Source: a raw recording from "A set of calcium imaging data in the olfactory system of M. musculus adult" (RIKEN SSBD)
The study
In vivo two-photon GCaMP imaging of sensory neurons, their axon terminals in olfactory bulb glomeruli, and mitral/tufted (M/T) cells, comparing activity during nasal airflow and during odors at several dilutions.

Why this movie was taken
It is one trial of many, in a living, tracheotomized mouse under artificial sniffing (one cycle per 0.6 s, inferred). It shows the olfactory bulb with GCaMP3 in M/T cells (dendrites in glomeruli, inferred). The odor is octylamine 1:100 (inferred from the file label), for 12 s; onset about 55 s is inferred, not recorded, so the end would be near 67 s. Both panels show the same 334 x 24 µm strip, 0.66 µm per displayed pixel. Top: gray fluorescence, fixed contrast, lightly smoothed. Bottom: dF/F against the mean of 48-53 s, blurred by 4 µm: black no change, red +30%, yellow +80%, white +150% or more, blue -25%, cyan -50%. Frames are 0.099 s apart, each the mean of 3 scans, covering 48.0-75.8 s of an 81 s recording. There is no motion or bleaching correction, so tissue movement can mimic signal changes.

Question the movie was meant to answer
Does M/T cell calcium in this strip change around the octylamine exposure and, if so, where, when and how in relation to the sniff cycle?

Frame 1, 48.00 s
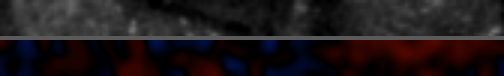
Mitral and tufted cells, the output neurons of the olfactory bulb, probably supply the signal here through the apical dendritic tufts they send into glomeruli. In each glomerulus, axons of sensory neurons sharing one odorant receptor release glutamate onto these tufts, while periglomerular and short-axon cells shape the drive through inhibition. GCaMP3 reports the resulting calcium entry through glutamate receptors and voltage-gated channels, but its slow kinetics blur individual spikes. In other work, sensory terminals and M/T cells follow the sniff rhythm even without odor (PMC7378796), an input that begins with air pressure on sensory neurons. The experiment asks how octylamine, an amine, alters that activity: added excitation, suppression or a shift in sniff timing.

About 7 s before the inferred odor onset, the strip crosses two broad, granular GCaMP-bearing territories, probably parts of glomeruli with interwoven dendrites. A dimmer zone separates them, and the dark oblique gap in it may be a blood vessel or unlabelled cells. The M/T cells look near rest: most dF/F is a weak patchwork of both signs, as expected from noise. The dimmer territory is coherently raised by about 4%, up to 8-10% in patches, which could be a sniff-driven calcium transient, spontaneous activity or slight tissue movement; a single frame cannot separate these.

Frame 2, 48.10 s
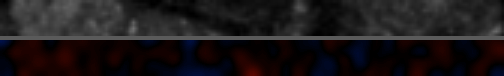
The M/T dendrites still appear to be at rest. The dimmer territory, raised by about 4% at 48.00 s, has slipped to about 1% within 0.1 s, while the brighter territory is now faintly and fairly evenly raised, by about 3%. GCaMP3 loses half its signal in roughly 0.13 s once calcium is removed at body temperature (40 times the 3.3 ms of its fast derivative, PMC4630588), and tissue calcium clears more slowly. A fall this small could still be the tail of a transient, so speed alone does not exclude a sniff-driven or spontaneous event. Slight tissue movement or frame-to-frame noise fits equally well.

The small positive spot lies in the dim zone between the territories, where low resting fluorescence inflates dF/F, so it is not evidence of a dendrite firing. A sniff-locked calcium rhythm would have to recur about every 0.6 s, roughly six frames, which two frames cannot test.

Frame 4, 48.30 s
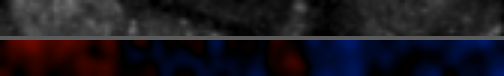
The M/T dendrites of the brighter glomerular territory probably gain calcium here, well before the inferred odor onset. Their faint 3% rise at 48.10 s grows to about 7% by 48.20 s, reaching 12% in patches, and is still about 5% at 48.30 s, filling the territory and stopping near its border. That fits shared sensory input reaching many tufts in one glomerulus, perhaps from airflow during a sniff; spontaneous activity is also possible.

The dimmer territory meanwhile slips about 4% below baseline. This need not mean inhibition: the reference averages several sniffs, so the trough of a rhythm would read negative. Because that territory was raised at 48.00 s, the two could be following the sniff at different phases.

The bright puncta barely shift sideways, arguing against lateral motion, but a slight tilt or focus change could also produce opposite signs. Recurrence after about 0.6 s would favor a sniff-locked source.

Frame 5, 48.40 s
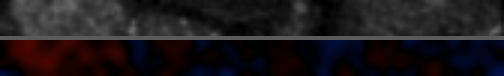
The M/T tufts of the brighter glomerular territory probably still hold slightly raised calcium: their rise of about 5% persists, still largely confined to that territory. Having lasted about 0.3 s, roughly half an inferred sniff cycle, it behaves more like a GCaMP3 transient than single-frame noise. Shared sensory drive during a sniff could produce it, although a small, smooth focus change is not excluded.

The dimmer territory is returning: it moves from about 4% below baseline at 48.20 s to about 1% below now, with what remains of the dip lying mostly in the dark zone beside it, where little resting fluorescence exaggerates small differences. So small and brief a dip is no evidence of inhibition. Its timing, lowest as the brighter territory is highest, is still what two opposite phases of one cycle would look like, and half a cycle cannot tell that from chance.

The elevation in the brighter territory has not yet been followed through a full 0.6 s cycle, so its link to sniffing remains untested.

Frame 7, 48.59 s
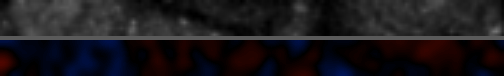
The M/T tufts of the brighter glomerular territory lose their small elevation: a rise of about 5% at 48.40 s is gone by 48.49 s and about 3% below baseline by 48.59 s. This is the falling half of the swing, since the territory was at baseline at 48.00 s and highest at 48.20 s. Calcium pumps and buffers could clear a small dendritic load this quickly, and the below-average level is simply the low phase if the reference averages many cycles. GCaMP3's lag makes the fall somewhat fast for calcium alone, so a small tilt or focus change remains a fair alternative.

As that territory falls, the dimmer one rises to only 1-2% above baseline, weakly and in patches. It was also raised at 48.00 s, about 0.6 s earlier, so the opposite signs now span one cycle. One repeat is not a rhythm, however, and opposite swings could also come from tissue tilting with breathing. The bright puncta hold position, which limits sideways drift but not axial movement.

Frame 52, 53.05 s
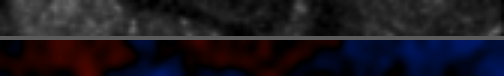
The M/T cells remain in their pre-odor resting state, but the intervening 4.5 s establish a rhythm. Both territories keep their granular dendritic texture with no lasting gain or loss of calcium, while the brighter glomerular territory swings by about 3% either side of its mean and the dimmer one by about 4%, both at the inferred 0.60 s sniff period and almost exactly opposite in phase. In the latest cycle the brighter territory peaks near 5% at 52.35-52.45 s, dips to about -2%, and peaks again at 53.05 s, when the dimmer one is near -5%.

Airflow-driven sensory input reaching the glomeruli at different times could produce this. The narrow labelled column between the territories swings with the brighter one, although unlabelled or weakly responding neuropil separates them, and the sign reverses sharply at the brighter glomerulus's border. That pattern suits separate glomerular inputs better than a smooth tilt of the whole tissue. Focus change still cannot be excluded, because it acts differently on each structure and the swings are small. These swings set the bar an octylamine response must exceed.

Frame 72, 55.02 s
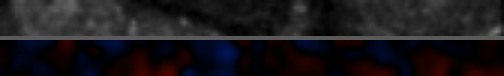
The M/T tufts are still in their airflow-only state as the inferred odor onset arrives, and neither glomerular territory has gained or lost calcium lastingly. The resting rhythm simply continues. Within one 0.6 s cycle, the brighter territory sits about 4-5% below baseline at 54.53-54.63 s and reaches about 3% above it at 54.93 s, when its earlier peaks (52.45 and 53.05 s) predict. The dimmer territory does the reverse, reaching 4% at 54.53 s and -5% at 54.83 s, and both are near baseline by 55.02 s.

Glomeruli whose sensory neurons respond to airflow at different sniff phases could alternate like this. Tissue movement in step with ventilation contributes somewhere: a bright spot in the narrow column brightens by about 12% at 54.93 s, then loses it within 0.1 s, faster than GCaMP3 should decay. The cycle is therefore real, but its source may be mixed.

The absence of an odor response is uninformative yet, since octylamine must still be inhaled and drive sensory neurons.

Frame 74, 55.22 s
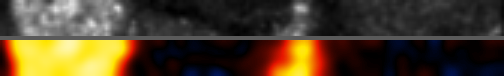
The M/T tufts of the brighter glomerular territory have begun a strong calcium response, almost certainly to octylamine. From baseline at 55.02 s, they reach about 30% above it at 55.12 s and about 100% at 55.22 s, far above the resting swings of about 3% either side. Odor-driven sensory axons probably release glutamate onto many tufts together, recruiting calcium entry through receptors and voltage-gated channels. The rise takes off from the rhythm's expected trough, as it would if the next inhalation carried odor on top of air, and its size rules out an ordinary airflow peak.

A narrow column between the territories rises in the same frames to about 75%. It swung in phase with this glomerulus before odor, so it may share or resemble its input: perhaps a second glomerulus's edge or a dendrite. The dimmer territory stays near baseline, so the drive is selective. Puncta brighten in place, and neighbouring tissue does not change, arguing against movement.

Neuropil between the responding region and the oblique gap stays silent: the active glomerulus, roughly 80 µm wide, is smaller than the territory I first treated as one unit.

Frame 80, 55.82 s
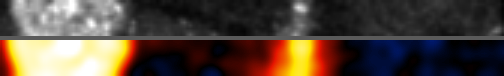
The M/T tufts of the responding glomerulus complete a first calcium surge and then keep most of it. They pass 150% above baseline by 55.32 s, peak around 55.42 s at perhaps 175% as judged from raw fluorescence, since the map saturates, and ease to about 130% by 55.72-55.82 s. The rise is fast and the fall slow and partial, as expected if a burst of sensory glutamate, probably from one inhalation, is followed by slow GCaMP3 decay. The narrow column follows the same course, reaching about 115% and settling near 80%, which suggests related sensory input.

The dimmer territory dips to 6-8% below baseline at 55.42-55.52 s, about 15% in patches, then recovers only to about -1%. The dip falls where the pre-odor rhythm predicts a trough, but it is deeper than any trough before odor and the following crest is missing. Lateral inhibition recruited by the active glomerulus could do this, as could reduced sensory drive; one cycle cannot tell them from movement. Whether the next sniff renews the surge remains to be seen.

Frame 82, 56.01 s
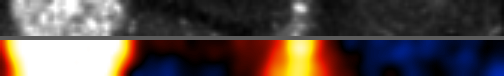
The M/T tufts of the responding glomerulus regain calcium, probably because the next inhalation delivers octylamine again and sensory axons release another pulse of glutamate. Their signal turns from its slow decline at 55.82 s back above 150% almost everywhere by 56.01 s, about 0.6 s after the first peak. The second rise starts from a high level because GCaMP3, and perhaps calcium itself, had not returned to rest, so successive sniffs would sum. The narrow column climbs in step, from about 80% to 100%.

One caution: on fluorescence already more than doubled, the pre-odor swing of about 6% from trough to peak would by itself add roughly 15% dF/F, and it was due to peak now. The rebound is nearer 25%, so breathing-related focus change could supply part of it but probably not all, and not the sustained response beneath it.

The dimmer territory is again about 5% below baseline, at its usual trough phase. What is new is the crest between the two troughs, which stopped at or below baseline instead of rising to about 4%, so its average level has fallen slightly. That fits weak lateral inhibition or less sensory drive, but not decisively.

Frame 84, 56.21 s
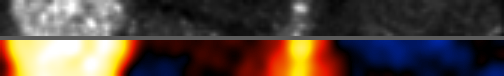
The M/T tufts of the responding glomerulus pass the peak of their second surge and begin to lose calcium. Their signal is above 150% almost everywhere at 56.01 s, just starts to slip at 56.11 s, and is roughly 130% by 56.21 s. The narrow column eases too, from about 100% to 80%. Sensory glutamate release has probably slackened between inhalations, letting pumps clear calcium while GCaMP3 lags. The pre-odor swing also fell at this phase, so focus change could contribute to the drop; the large response beneath it persists, with puncta in place.

The dimmer territory stays about 5% below baseline in all three frames, 10-13% in patches. Averaged over a whole sniff cycle it is now about 4% low, beyond anything before odor, and repeat trials show a similar 3-6% drop just after their own onsets. This strengthens the case for a small odor-linked suppression. In other work, M/T suppression usually accompanies a fall in glutamate input and gives little support to lateral inhibition (PMC8059884), so reduced airflow-driven input is at least as likely here. An odor-timed movement is not excluded.

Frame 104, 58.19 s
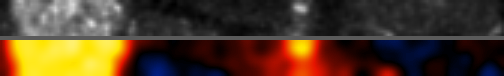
The M/T tufts of the responding glomerulus keep following the sniff cycle while their odor response slowly declines. Calcium signal climbs from about 100% at 57.60 s to roughly 130% at 57.79-57.89 s, then falls to about 90% by 58.19 s, with the peak still at the 0.6 s phase set by the earlier surges. At matching phases, 57.99 s is lower than 56.21 s, so the decline is real. Sensory adaptation or feedback inhibition of sensory terminals could cause it. The swing is about a fifth of total fluorescence, some three times its pre-odor proportion, so most of it is probably odor pulses and only a minor part movement.

The narrow column weakens too, mostly in its lower half, so its parts may belong to different dendrites.

The dimmer territory is back near baseline, so any suppression there was brief. At its edge, a thin process already faintly labelled at rest, but absent from the map at 56.21 s, stays raised by about 20-30% through the whole cycle. It is probably a delayed response in one neurite, though a slight shift of such a small structure could mimic it.

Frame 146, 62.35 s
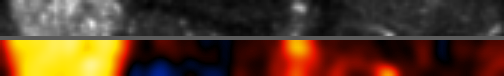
The M/T tufts of the responding glomerulus have settled from early decline into a sustained, sniff-modulated plateau, with octylamine still inferred to be present. Their calcium signal rises from about 85% at 61.75 s to about 130% at 62.05 s, with some tufts near 150%, then returns to about 90% by 62.35 s, closely matching the same phases seven cycles earlier. Sensory adaptation and feedback inhibition, if they caused the decline, have probably reached balance with the repeated odor drive. The narrow column also persists, cycling between about 50% and 80%, so its earlier weakening did not continue.

The small process bordering the dimmer territory has strengthened from 20-30% to 50-60% and stays raised all cycle. Two repeat trials with the same framing show it building over the same seconds, so a slow neurite response is much likelier than chance drift of about 1 µm.

The dimmer territory dips only patchily around 62.05 s and is about 9% positive by 62.35 s, so it is not held suppressed. A patch of neuropil just beside the responding glomerulus stays about 4-7% low, possibly local inhibition or slow tissue displacement.

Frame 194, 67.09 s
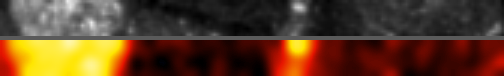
The M/T tufts of the responding glomerulus hold their sniff-modulated plateau to the inferred end of the octylamine exposure. Calcium signal again peaks at about 125% around 66.80-66.90 s and eases to just under 90% by 67.09 s, much as it did eight cycles earlier, so adaptation has cost little further response. No offset is evident yet; residual odor and GCaMP3's slow decay would delay it anyway.

The narrow column peaks near 115% in its upper part, matching its first surge and somewhat above the 100% reached around 62 s, while its lower part reaches about 75%. Its dendrites may be summing input slowly, though focus drift could brighten so small a structure.

The process bordering the dimmer territory has lost most of its 50-60% rise and now holds 10-20%, although odor is still inferred to be present. Its event was therefore transient; input that came late and then faded would explain it.

The dimmer territory is near 1-3% at the glomerulus's peak and about 10% positive by 67.09 s, its usual crest phase but higher than the pre-odor crests. Nothing here supports sustained inhibition.

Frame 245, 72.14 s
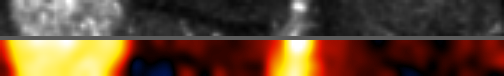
The M/T tufts of the responding glomerulus stay active about 5 s after the inferred end of octylamine, but the odor pulses have ended. The surge due at 67.4-67.5 s reaches only about 105%, the sniff swing then halves, and by 70-72 s it is only about 2% either side. The mean signal dips to about 93%, climbs back to nearly 120% by 70.3 s and is about 106% now. Meanwhile the dimmer territory steps up to 14% above baseline by 68 s, and still averages about 11%. Repeat trials show a similar step 12 s after their own onsets, so this probably marks odor end.

The dimmer territory keeps its 0.6 s swing, so the sniff cycle evidently continues. Octylamine still carried in the airstream should then arrive in pulses; odor held in mucus, or sensory or M/T firing that outlasts it, suits the tonic signal better. In other work some glomeruli receive slowly decaying glutamate after odor (PMC8059884), and others become active only afterwards (PMC13066794), as the dimmer territory may here.

The narrow column has grown steadily since odor end, from about 70% to over 115%, saturating the map at its core. A continuous bright process is now clear there, favoring a slowly recruited dendrite, although focus drift could contribute.

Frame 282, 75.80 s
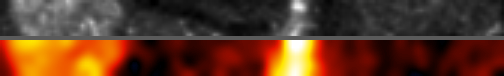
The M/T tufts of the responding glomerulus are now switching off: their calcium signal has fallen from about 105% at 72.14 s to about 70% by 75.21-75.40 s and 55% by 75.80 s. The fall began around 72.5 s. This delayed, gradual offset, slower than GCaMP3 decay, fits waning sensory drive or a fading afterdischarge. Patches that stay near 70-80% suggest that some tufts are shutting off later.

The glomerulus still shows no sniff rhythm: a surge was due around 75.25 s and again by 75.80 s, yet only a slight bump appears near the first and the signal is lowest at the second. The dimmer territory still swings by about 3% either side at 0.6 s, which argues that the airflow has not stopped and that each inhalation now brings this glomerulus little drive.

The narrow column stays at about 120-140% while the glomerulus declines, so shared sensory input alone no longer explains it. It may be a dendrite with prolonged firing or slow calcium clearance, though focus drift remains possible. The dimmer territory still averages about 9% above baseline, a modest after-effect that has outlasted the odor by several seconds.

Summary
Mitral and tufted (M/T) cells receive odor input where sensory axons contact their dendritic tufts in glomeruli; local interneurons can inhibit both partners. Before 55 s, the tissue was near rest, with a 0.60 s rhythm of about 3-4% either side, opposite in the two glomerular territories, that could be airflow-driven calcium or breathing movement. At 55.12-55.22 s, tufts of one glomerulus, roughly 80 µm wide, gained calcium steeply, exceeding 150% by 55.32 s and peaking around 55.42 s. Their response declined over the next few seconds, probably through adaptation or feedback inhibition, then held a plateau cycling between about 85% and 130% to 67 s. At 67.2-67.5 s, 12 s after onset, the sniff pulses weakened sharply and were almost gone by 70 s, yet the mean signal dipped only to 93% and recovered to nearly 120% before falling from about 72.5 s to 55% at 75.80 s. A narrow structure nearby responded at the same onset and strengthened after odor end. The dimmer territory showed no early excitation but stepped up to about 14% at odor end.

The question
The movie largely answers it. Calcium rises in one glomerulus and one narrow structure, starting at 55.12 s, too abrupt, large and local for movement. Three repeat trials give the same response, starting at 55.0-55.5 s, so octylamine is the likely cause, but no odorless trial was available and true latency cannot be measured. The dimmer territory is about 4% low for its first 1-2 s, a small drop repeated across trials, then returns to baseline and rises after 67 s. The glomerulus is modulated at the sniff period, about a fifth of total fluorescence peak to trough, three times the pre-odor proportion. That swing collapses after 67 s although fluorescence stays doubled and the dimmer territory keeps its rhythm, so it is mainly odor drive, with movement a minor part. Odor pulses peak at the same phase as this glomerulus's resting rhythm: amplitude changes, timing hardly does. Without an airflow trace the true sniff phase is unknown.

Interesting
First, glomerular activity outlasts odor end by several seconds and turns from pulsed to tonic. Because the 0.6 s rhythm continues elsewhere, octylamine lingering in the delivered air fits poorly; odor retained in mucus, prolonged sensory release, or persistent M/T firing fit better, though slice work finds little recurrent excitation among tufted cells (PMC8664379). I am confident in the persistence and the change of mode, both repeated across trials. Recording odor concentration and imaging sensory terminals would separate the explanations.

Second, the dimmer territory rises as odor ends. M/T glomerular ensembles active only after odor are known in mice (PMC13066794), so this may be an offset response or release from weak suppression. It repeats in all three other trials, but a focus shift linked to the odor valve is not excluded. A calcium-insensitive label would test that.

Third, the narrow structure stays at 120-140% at 75.80 s while the glomerulus declines, although both rose together, and this late growth recurs in every repeat. It could be a dendrite, or the edge of another glomerulus, with prolonged firing or slow calcium clearance. A volume scan, then tracing its cell, would test this.

Fourth, a thin process bordering the dimmer territory rose after about 2 s, reached 50-60% near 62-63 s and largely faded by 67 s, during the odor. Two repeats with matching framing show the same course, so a delayed, transient neurite response is likely; the third was framed differently and did not show it. Which cell it belongs to is unknown.

